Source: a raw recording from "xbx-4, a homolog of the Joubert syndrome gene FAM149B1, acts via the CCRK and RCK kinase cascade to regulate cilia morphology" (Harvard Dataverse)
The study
The authors film GFP-tagged XBX-4, the worm homolog of the Joubert syndrome protein FAM149B1, in sensory cilia of live wild-type and dyf-18 mutant worms (DYF-18 is the worm CCRK kinase), and make kymographs and particle velocity measurements.

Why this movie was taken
It is one of many recordings of amphid, phasmid and AWA cilia, collected to compare XBX-4 between genotypes. All recordings were deposited, including ones not used for kymographs, so particle movement should not be assumed. This one is the tail of a dyf-18 mutant, imaged at the phasmid cilia. Grey is XBX-4::GFP, expressed from the xbx-4 promoter (promoter and tag order inferred from the file name); dendrites and tissue autofluorescence may also appear. Single plane, one channel, 266 frames 0.301 s apart, 0 to 79.7 s; full field 512 x 512 px, 0.133 µm per pixel. No stimulus is recorded; age, immobilisation and orientation are unknown. Smoothed, fixed contrast with gamma 0.5, no bleach correction; bright spots may clip. The stack was probably motion-aligned, so shifting black edges and whole-image jumps or rotations can be artefacts.

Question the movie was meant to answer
Where is XBX-4::GFP in phasmid cilia lacking normal DYF-18, and do any particles move along them, in which direction and how fast?

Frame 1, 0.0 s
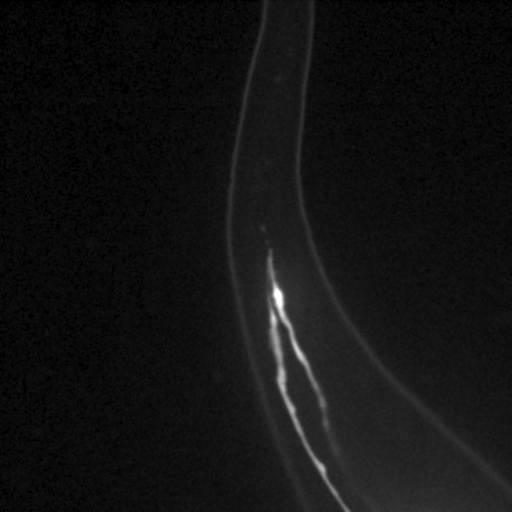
The phasmids are paired chemosensory organs in the worm's tail. On each side, the PHA and PHB neurons send dendrites from cell bodies in the lumbar ganglion back toward the tail, and each dendrite ends in a cilium that reaches the outside through a channel of glial cells. Cilia are built and maintained by intraflagellar transport: in wild type, kinesin-II and OSM-3 carry trains toward the tip at about 0.5 to 1.3 µm/s, and dynein brings them back. In other work, DYF-18 and the related kinase DYF-5 restrain ciliary length and regulate this motor traffic. The movie tests where XBX-4 goes, and whether it travels, when DYF-18 is defective.

Here XBX-4::GFP fills two dendrites running from the wider body toward the tapering tail. It is most concentrated in a swelling where they converge, probably a ciliary base or periciliary compartment. Beyond it a thinner, dimmer process extends about 6 µm, most likely a cilium, with faint puncta past its visible end. The other dendrite is thicker and beaded near its end, so its base is harder to place. XBX-4 thus appears able to enter the cilium yet is largely dendritic, though saturation prevents reading a ratio. One frame cannot show transport.

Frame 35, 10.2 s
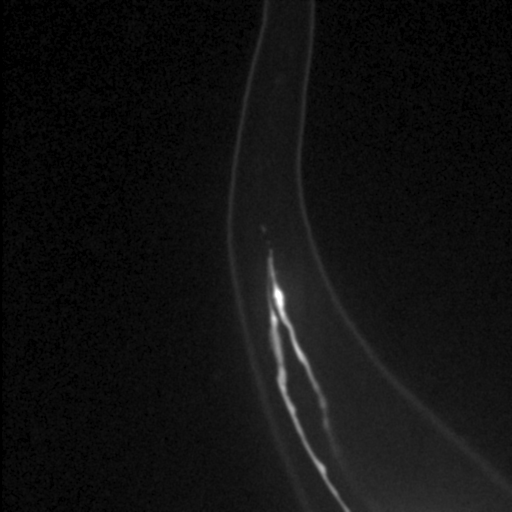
XBX-4::GFP keeps its overall distribution over these 10 s, yet a little of it is already moving. The swelling at the presumed ciliary base stays the most concentrated site, the thin process beyond it keeps its length, and the beads along both dendrites stay where they were. From about 5 s, however, a faint local excess of XBX-4 creeps toward the tail tip along the dim strand that continues from the thicker dendrite beside the swelling. It advances at about 0.25 µm/s, well below normal anterograde intraflagellar transport.

The direction and steady advance suggest a slow train or a cluster riding on one, though a single faint particle is weak evidence. The stationary beads are probably local widenings of the dendrite or XBX-4 that is not in transit.

The faint puncta past the visible end of the process also keep their positions. They could be XBX-4 held in a distal segment that is dim or out of focus, or unrelated tissue fluorescence.

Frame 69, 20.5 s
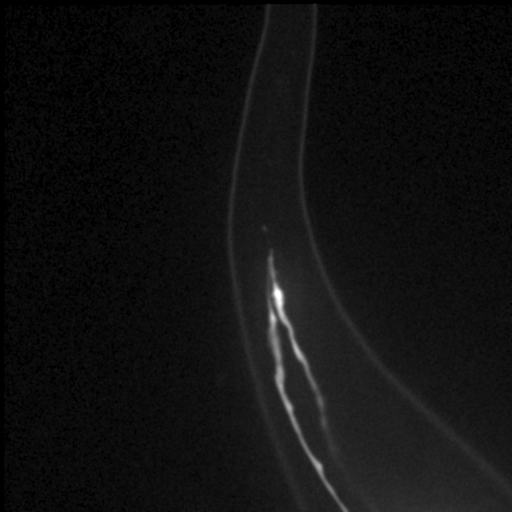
XBX-4::GFP continues to travel slowly tipward while its overall pattern holds. The particle that set out earlier passes beside the swelling and, by about 17 s, enters the region where the strand joins the thin process, still moving at about 0.25 µm/s. The presumed ciliary base remains the richest site, the process neither lengthens nor shortens, and the beads hold their places. Both dendrites also shift slightly together with the body outline, which is tail movement or alignment and not transport.

The thicker dendrite continues as this dim strand beside the swelling and joins the thin process. The process may therefore hold two overlapping cilia, one from each dendrite. Movement along the strand supports the idea that it is a cilium.

Near its end the thicker dendrite begins to change too: from about 17 s a stretch roughly 1 µm long, just bodyward of its last bead, loses XBX-4 signal, as if something that excludes the protein has moved in or the dendrite has thinned locally. Both faint puncta beyond the process persist in place.

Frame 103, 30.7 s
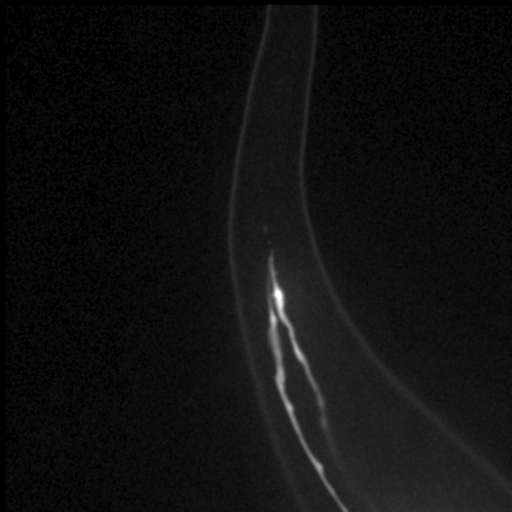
In the thicker dendrite, a gap poor in XBX-4 moves toward the cell body during these 10 s. It is deepest around 22 to 27 s, when the signal is about a third lower at its centre, and it drifts bodyward at only 0.1 to 0.2 µm/s before becoming shallower. A mitochondrion or other large organelle that excludes the protein could do this while moving away from the dendritic ending; a travelling constriction is another possibility. The movie cannot tell which.

Beyond the last bead, another faint XBX-4 particle creeps tipward along the strand at roughly 0.2 µm/s from about 24 s. The swelling stays richest, the process keeps its length and the dendritic beads stay in place, so this traffic causes no net redistribution.

Two puncta now stand clearly beyond the process, at about 7 and 9 µm from the swelling. Neither advances, so they are not moving trains. They lie roughly in line with the process, favouring a dim distal ciliary segment that holds patches of XBX-4, but without a ciliary marker unrelated tissue fluorescence remains possible.

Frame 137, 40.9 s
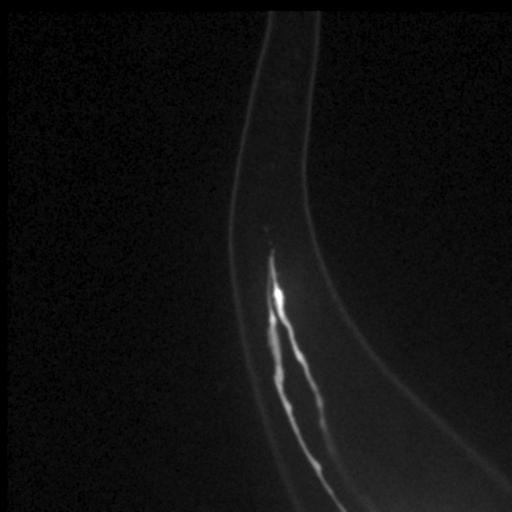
XBX-4::GFP particles again move tipward. From about 30 s one emerges at the tip side of the swelling and advances some 3 µm into the thin process by 41 s, at about 0.26 µm/s, while a fainter one follows the neighbouring strand at about 0.3 µm/s. These small excesses ride on a larger steady signal, so the swelling, the length of the process and the dendritic beads look unchanged.

The XBX-4-poor gap in the thicker dendrite drifts a little farther bodyward and fades by about 38 s.

At 37.3 s the swelling, process and dendrites brighten together by 15 to 20% within about two frames, while the farthest punctum dims over the next few seconds. Body autofluorescence does not change. Simultaneous gain at every site is too fast for protein delivery, so the focal plane probably shifted relative to the tail.

The thicker dendrite's strand is now better separated from the swelling before it meets the process. It narrows just past a small bead about 3 µm bodyward of the swelling, and particles can be followed only beyond that bead. The bead is therefore probably the second ciliary base, with the two cilia starting at staggered positions; a transition zone marker could confirm it.

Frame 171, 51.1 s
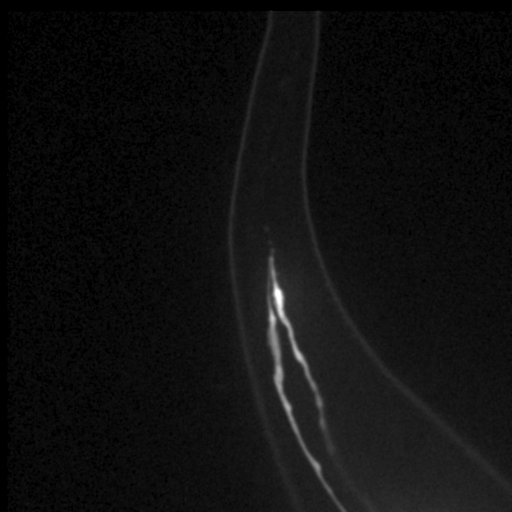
XBX-4::GFP moves tipward along the process in successive particles. One advances from about 4 to 6.6 µm past the thicker dendrite's last bead between 43 and 50 s, at about 0.35 µm/s, and another starts near the bead at about 48 s. The tail is now very still, so this progress is not body movement. The speed is below the usual range for anterograde intraflagellar transport, and no returning particle is seen, although returning particles that are faint or fast would be missed.

Transport leaves the larger pattern intact: the presumed ciliary base remains the richest site and the dendritic beads keep their places. Most XBX-4 is thus either stationary or moving diffusely.

The last 1 µm of the process looks set off as a faint punctum. Its end stays at the same distance, so the cilium has not shortened. The two puncta beyond it remain at their sites, the farther one still only about half to two-thirds as intense as at 30 s. A thin distal segment holding patchy XBX-4, at a slightly different focus since the step at 37 s, would look like this.

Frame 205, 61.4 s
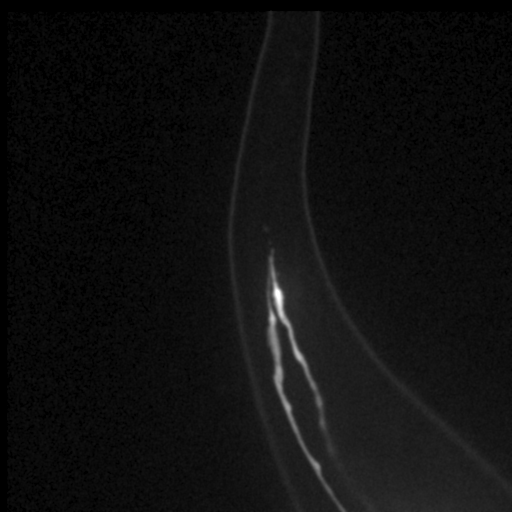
XBX-4::GFP is still being carried tipward. The particle that left the region of the second, bodyward base at about 48 s advances steadily past the swelling, at about 0.25 µm/s over its whole run, and is in the shared process by 61 s. A second one follows several seconds behind on the same strand, from about 56 s. Such slow, repeated movement in one direction is hard to explain by diffusion or focus drift, and fits particles carried by an anterograde motor. It continues for several micrometres beyond the second base, much farther than a transition zone, where kinesin-II is known to move slowly in wild type (PMC11043347).

The presumed ciliary base stays richest and the dendritic beads stay in place. The swelling, process and dendrites all lose several percent of their signal together, so bleaching is likelier than export of XBX-4.

The process keeps its length, and the two distal puncta remain in place with no clear change beyond noise. Particles are followed into the process, but none can be followed from its end to these puncta.

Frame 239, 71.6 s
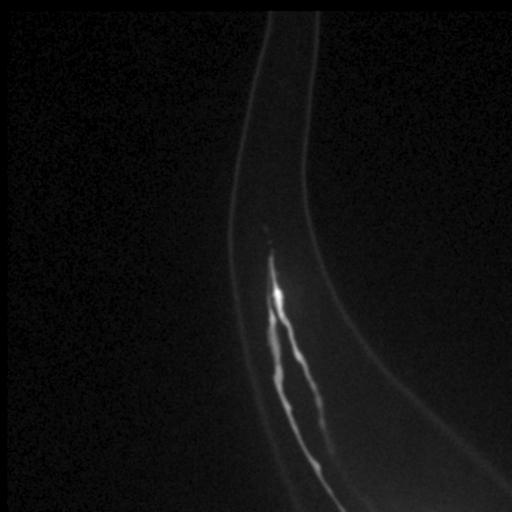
XBX-4::GFP traffic now shows two particles at once on the same strand. The one that followed at 56 s travels through the shared process and nears its end by about 72 s, speeding up from roughly 0.2 µm/s beside the swelling to about 0.36 µm/s farther out. Behind it a third particle sets out about 1 µm past the thicker dendrite's last bead at 63 s. In wild type, trains speed up as kinesin-II gives way to OSM-3; a similar handover could produce this acceleration, but the motor is not labelled here.

No net redistribution follows: the presumed ciliary base remains richest, the process ends at about the same place, and the dendritic beads have not moved. Material that arrives must therefore return, be released or spread diffusely, or be too little to shift the pool. Return traffic is not resolved.

The two puncta beyond the process stay in place without a clear change. Patchy XBX-4 in a thin distal segment near the focal limit still fits best.

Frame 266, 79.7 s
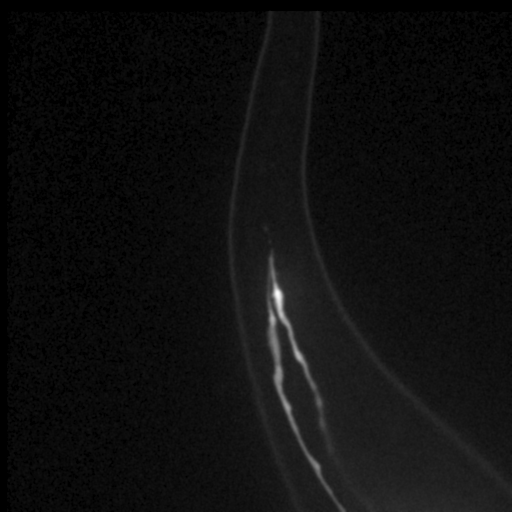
XBX-4::GFP is still moving tipward as the recording ends. The leading particle comes within about 1 µm of the end of the process by 75 s, and the one behind it is about 5 µm past the thicker dendrite's last bead by 78 s, at about 0.25 µm/s. Meanwhile the bulk pattern is much as it began: the presumed ciliary base is still the richest site, the thin process keeps its length, and the beads along both dendrites have not moved. Both puncta beyond the process remain at their sites.

A directed minority therefore travels through a larger steady pool. That pool could be retained or freely diffusing, since diffusion would also hold a steady pattern while molecules exchanged quickly. Photobleaching and recovery could separate these.

In this dyf-18 tail, then, XBX-4 is mainly dendritic and concentrated near the presumed ciliary bases, and some of it enters the cilium and moves toward the tip at about 0.2 to 0.35 µm/s. Particles returning from the tip are not resolved, and faint or fast ones could be missed. Matched wild-type recordings are needed to test whether DYF-18 loss causes the slowness.

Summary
Phasmid neurons send dendrites into the tail, each ending in a sensory cilium. Known work shows that kinesin motors carry intraflagellar transport trains to the tip, dynein returns them, and DYF-18 limits ciliary length (PMC9391949). In this dyf-18 mutant, XBX-4::GFP fills two dendrites, is richest in a swelling that is probably a ciliary base, and extends more weakly into a thin process about 6 µm long. A strand from the thicker dendrite, visible throughout, runs beside the swelling into the process, so two cilia probably overlap there. The bulk distribution and the length of the process do not change over 79.7 s, but faint particles repeatedly move tipward along the strand and process at about 0.2 to 0.35 µm/s, most clearly from 43 s. Between about 17 and 38 s, a gap poor in XBX-4 forms in the thicker dendrite and drifts bodyward. A sudden gain at 37.3 s in all the neuronal compartments is probably a focus shift; otherwise the signal declines slowly, as bleaching would produce. Two faint puncta beyond the process stay in place.

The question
The movie answers the question largely. For location, XBX-4::GFP is mainly dendritic, concentrates near presumed ciliary bases, and probably enters the cilium in smaller amounts, from 0 to 79.7 s. No ciliary marker confirms those compartments, and clipping prevents a ratio. For movement, yes: at least six particles move tipward, each only about 10% above the local signal. Clear examples run at 5 to 17 s, 43 to 50 s, 48 to 63 s, 56 to 75 s and 63 to 78 s. Typical speed is about 0.25 µm/s, below the usual 0.5 to 1.3 µm/s in wild type. No returning particle is resolved, but ones this faint moving at 0.6 µm/s or more would be missed. Another dyf-18 tail of the dataset shows a similar tipward speed, about 0.27 µm/s; a third gave no clear result. One wild-type tail gives only a weak tipward tendency near 0.5 µm/s and another none, so slowing by loss of DYF-18 is suggested, not established.

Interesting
1. XBX-4 moves slowly and may speed up toward the tip. One particle goes from about 0.2 to 0.36 µm/s (56 to 75 s). It could ride a train whose kinesin-II hands over to OSM-3, or one that is slowed throughout. Confidence is high for tipward movement, low for the motor. Co-imaging XBX-4 with an IFT protein and each kinesin would test it.

2. The two cilia may start at staggered positions. A bead on the thicker dendrite lies about 3 µm bodyward of the main swelling, its strand narrows beyond it, and moving particles are followed only past it. That would make this cilium about 9 µm long to the visible end of the process. Confidence is moderate. A transition zone marker with PHA- and PHB-specific labels would test it.

3. A gap poor in XBX-4 about 1 µm long forms near the end of the thicker dendrite at about 17 s and drifts bodyward at 0.1 to 0.2 µm/s until about 38 s. It could be a mitochondrion or other organelle that excludes the protein, or a travelling constriction. The gap is clear, its cause is not. A mitochondrial label and a membrane label would distinguish these.

4. XBX-4 may sit in patches in a thin distal segment. Two puncta stay about 7 and 9 µm from the swelling, in line with the process. They could be retained protein, stalled trains or unrelated fluorescence. Confidence is low to moderate. A ciliary membrane or tubulin marker in z-stacks would help.

